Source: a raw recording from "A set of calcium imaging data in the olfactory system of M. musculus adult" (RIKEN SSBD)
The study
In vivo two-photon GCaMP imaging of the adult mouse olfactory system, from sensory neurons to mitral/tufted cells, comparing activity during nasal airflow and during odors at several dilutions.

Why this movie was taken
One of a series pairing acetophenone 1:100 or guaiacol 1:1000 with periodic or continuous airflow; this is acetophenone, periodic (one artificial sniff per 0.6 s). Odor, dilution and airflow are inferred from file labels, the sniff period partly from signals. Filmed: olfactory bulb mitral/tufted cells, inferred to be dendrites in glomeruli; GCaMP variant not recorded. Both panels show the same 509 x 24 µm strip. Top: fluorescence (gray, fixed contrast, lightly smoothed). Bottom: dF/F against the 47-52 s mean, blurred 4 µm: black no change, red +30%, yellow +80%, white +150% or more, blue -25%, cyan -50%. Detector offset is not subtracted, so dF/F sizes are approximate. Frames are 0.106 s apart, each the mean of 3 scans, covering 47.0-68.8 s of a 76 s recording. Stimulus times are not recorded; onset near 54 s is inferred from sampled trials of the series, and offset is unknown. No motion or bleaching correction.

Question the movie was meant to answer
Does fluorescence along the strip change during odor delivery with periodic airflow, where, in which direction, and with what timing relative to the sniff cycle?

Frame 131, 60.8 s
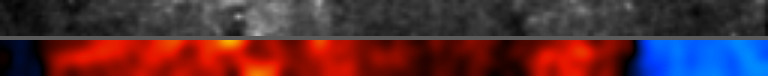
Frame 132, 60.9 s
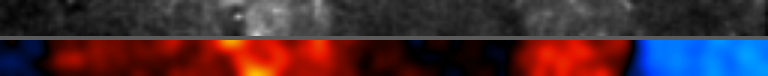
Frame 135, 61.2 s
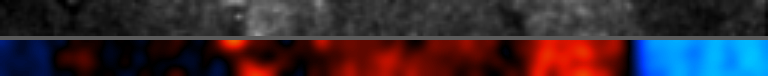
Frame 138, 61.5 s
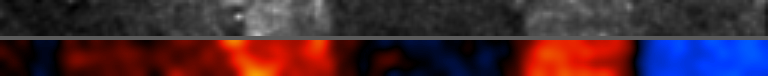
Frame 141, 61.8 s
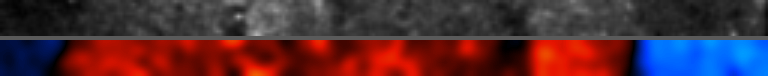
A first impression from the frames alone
A glomerulus nearly silent during odor switches on as odor drive ends and stays on. Seen: this territory stays near its mean through the odor response. It then rises to about 20-25% by 60.8 s, grows to about 45% by 62.0 s and remains 25-55% up to 68.8 s, with sharp borders and small sniff-locked modulation. It rises while the near-end and middle tufts drain and while the far glomerulus falls silent. The notes record a similar rise in the repeat and continuous-airflow acetophenone trials, which weakens random drift. Inference: this could be an offset response of the tufts, either delayed receptor excitation or release from inhibition that acted throughout odor. Growth over several sniffs and persistence for 8 s do not fit simple, brief rebound.

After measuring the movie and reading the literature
A glomerulus that responds after the smell ends
In three of three acetophenone recordings from a mouse's smell centre, one cluster of output-cell dendrites responded little at first and was strongly active after the smell ended; the rise stepped up at the end of the smell in both pulsed-airflow recordings, but had already begun during the smell in the single continuous-airflow one.

What cannot be tested comes first. Odor duration is never varied, valve times and blanks are absent, and neither receptor axons nor inhibition were examined. Mechanism is therefore inference.

What is seen is solid. A sharply bordered territory about 66 µm wide stays at its mean through most of a roughly 6 s acetophenone response (+0.01 to +0.02 at 56.5-60.2 s), then reaches +0.43 at 63-65 s and is still +0.35 at the end. The late rise occurs in 3 of 3 acetophenone movies and 0 of 3 guaiacol movies, where the same dendrites are excited early and then fall below baseline.

Could processing have made it? The baseline is a fixed 47-52 s mean, three scans are averaged, and blur is 4 µm; none can create a bordered, odor-specific change over seconds. Hidden black level does alter its size. Shift is about 0.2 µm at most, no frame is duplicated, and fine texture doubles. The excerpt ends at 68.8 s, so the full duration is unknown.

Timing narrows the claim. In 2 of 2 periodic trials the core's slope jumps from 0.00 and 0.05 to 0.67 and 0.64 of baseline per second at the last odor pulse; pre-odor slopes never exceed 0.27. In the one continuous trial there is no step: slope is 0.25 before and 0.29 after, and the 3-SD crossing is at 57.05 s. That trial's ramp is shared by the dark gap and by the near, middle and bright neighbours, so it is weak evidence for a private slow drive and equally weak evidence against an offset response. I withdraw the statement that the steepest rise follows the last pulse in all three trials; it depends on smoothing.

I favour slow excitation restrained during strong periodic odor drive and unmasked afterwards (about 50%). Haze-corrected signal falls below baseline during odor in both periodic trials (-0.22, -0.44) but not in the continuous one (-0.01), and the correction is model-dependent. The added signal is tonic, with sniff-locked amplitude 0.0203 before and 0.0181 after. A pure offset response (22%), fixed-delay excitation (12%) and residual odor (12%) remain possible. Bulbar inhibition should not be assumed: in one study M/T suppression was nearly always matched by suppressed glutamate input.

The source paper was not readable. The nearest paper opened, PMC3578271, reports OFF responses in 2% of responding glomerular regions and verified offset-locking in cells by varying duration. What remains new is modest: an 8 s, repeatable plateau in one glomerulus of one strip. It is a new case of a known kind.

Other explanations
1. Pure offset response or release from inhibition, about 22%. For: 2/2 periodic trials step at the last pulse; the early ramp in 129 is partly shared across the strip, so 129 refutes it less firmly than I first said. Against: growth over 2-3 s, persistence for 8 s, no step in 129.

2. Slow excitation at a fixed delay from onset, unrelated to offset, about 12%. For: 129 ramps during odor; odor duration is the same in every file; near and middle tufts outlast guaiacol. Against: crossings at 57.05, 60.44 and 60.75 s for the same onset (54.72-54.83 s), and the abrupt step in 2/2 periodic trials.

3. Residual odor at a falling concentration that excites T without suppressing it, about 12%. For: a lower concentration after offset is plausible, and non-monotonic M/T glomerular responses are described (PMC11908152, abstract). Against: the added signal is not sniff-pulsed, though odor held in mucus could act tonically. Untestable here.

4. Focus shift, motion, haze or brain-state drift, about 4% for the rise in periodic trials; a larger part of the ramp and tail in 129. For: shared slow changes in 129; residual texture correlation 0.67-0.76 after odor. Against: sharp borders, shift at most about 0.2 µm, opposite sign with guaiacol at the same clock times, 3/3 repeat.

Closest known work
Nearest opened: PMC3578271 (passages read). Mouse juxtaglomerular neurons and glomerular regions: OFF responses in 3% of responding cells and 2% of 91 responding glomerular regions; varied odor durations showed that OFF cells follow offset; 4 of 7 odor-inhibited neurons rebounded. Same: a glomerular region excited after odor. Left as new: an M/T-population (inferred) plateau lasting 8 s, repeated in 3/3 trials, in a glomerulus that a second odor drives at onset.

PMC8059884 (passages read): glutamate onto M/T dendrites shows slow facilitating rises, prolonged decay after offset, biphasic responses in 3.5% of glomerulus-odor pairs; M/T calcium suppression is nearly always matched by suppressed glutamate. Same: slow and outlasting drive. Differs: the passages read do not describe a glomerulus held at baseline during odor that then turns on.

PMC11908152 (abstract only; keyword read found no offset text): non-monotonic concentration responses.

PMC7335155 (passages read): odor antagonism in sensory neurons; passages read do not treat offset.

PMC3610170 (passages read): apparent offset responses can come from sniff bursts; artificial sniffing (inferred) argues against that here.

PMC3761593 (Patterson 2013, 'odor afterimage'; not openable) and Matsumoto 2009 (persistent mitral discharge): titles only, possible close precedents.

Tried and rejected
Lateral motion (shift at most 0.35 display px). Duplicate frames (none). Saturation (0.05%). Flat haze as the cause of the rise: texture in T doubles and a bright spot emerges. Recording-time drift: guaiacol goes the other way. Spread from the middle tuft: it falls (-2.0 and -1.65 per s) while T rises, and the post-odor profile peaks inside T.

Rejected claims of mine: steepest rise tied to offset in all three trials (depends on smoothing; no step in 129); the first-sniff rise as proof of early excitation (0.06-0.13, against 0.16 in the adjacent gap); the ramp in 129 as clean evidence of T's own slow drive (shared by gap and neighbours).

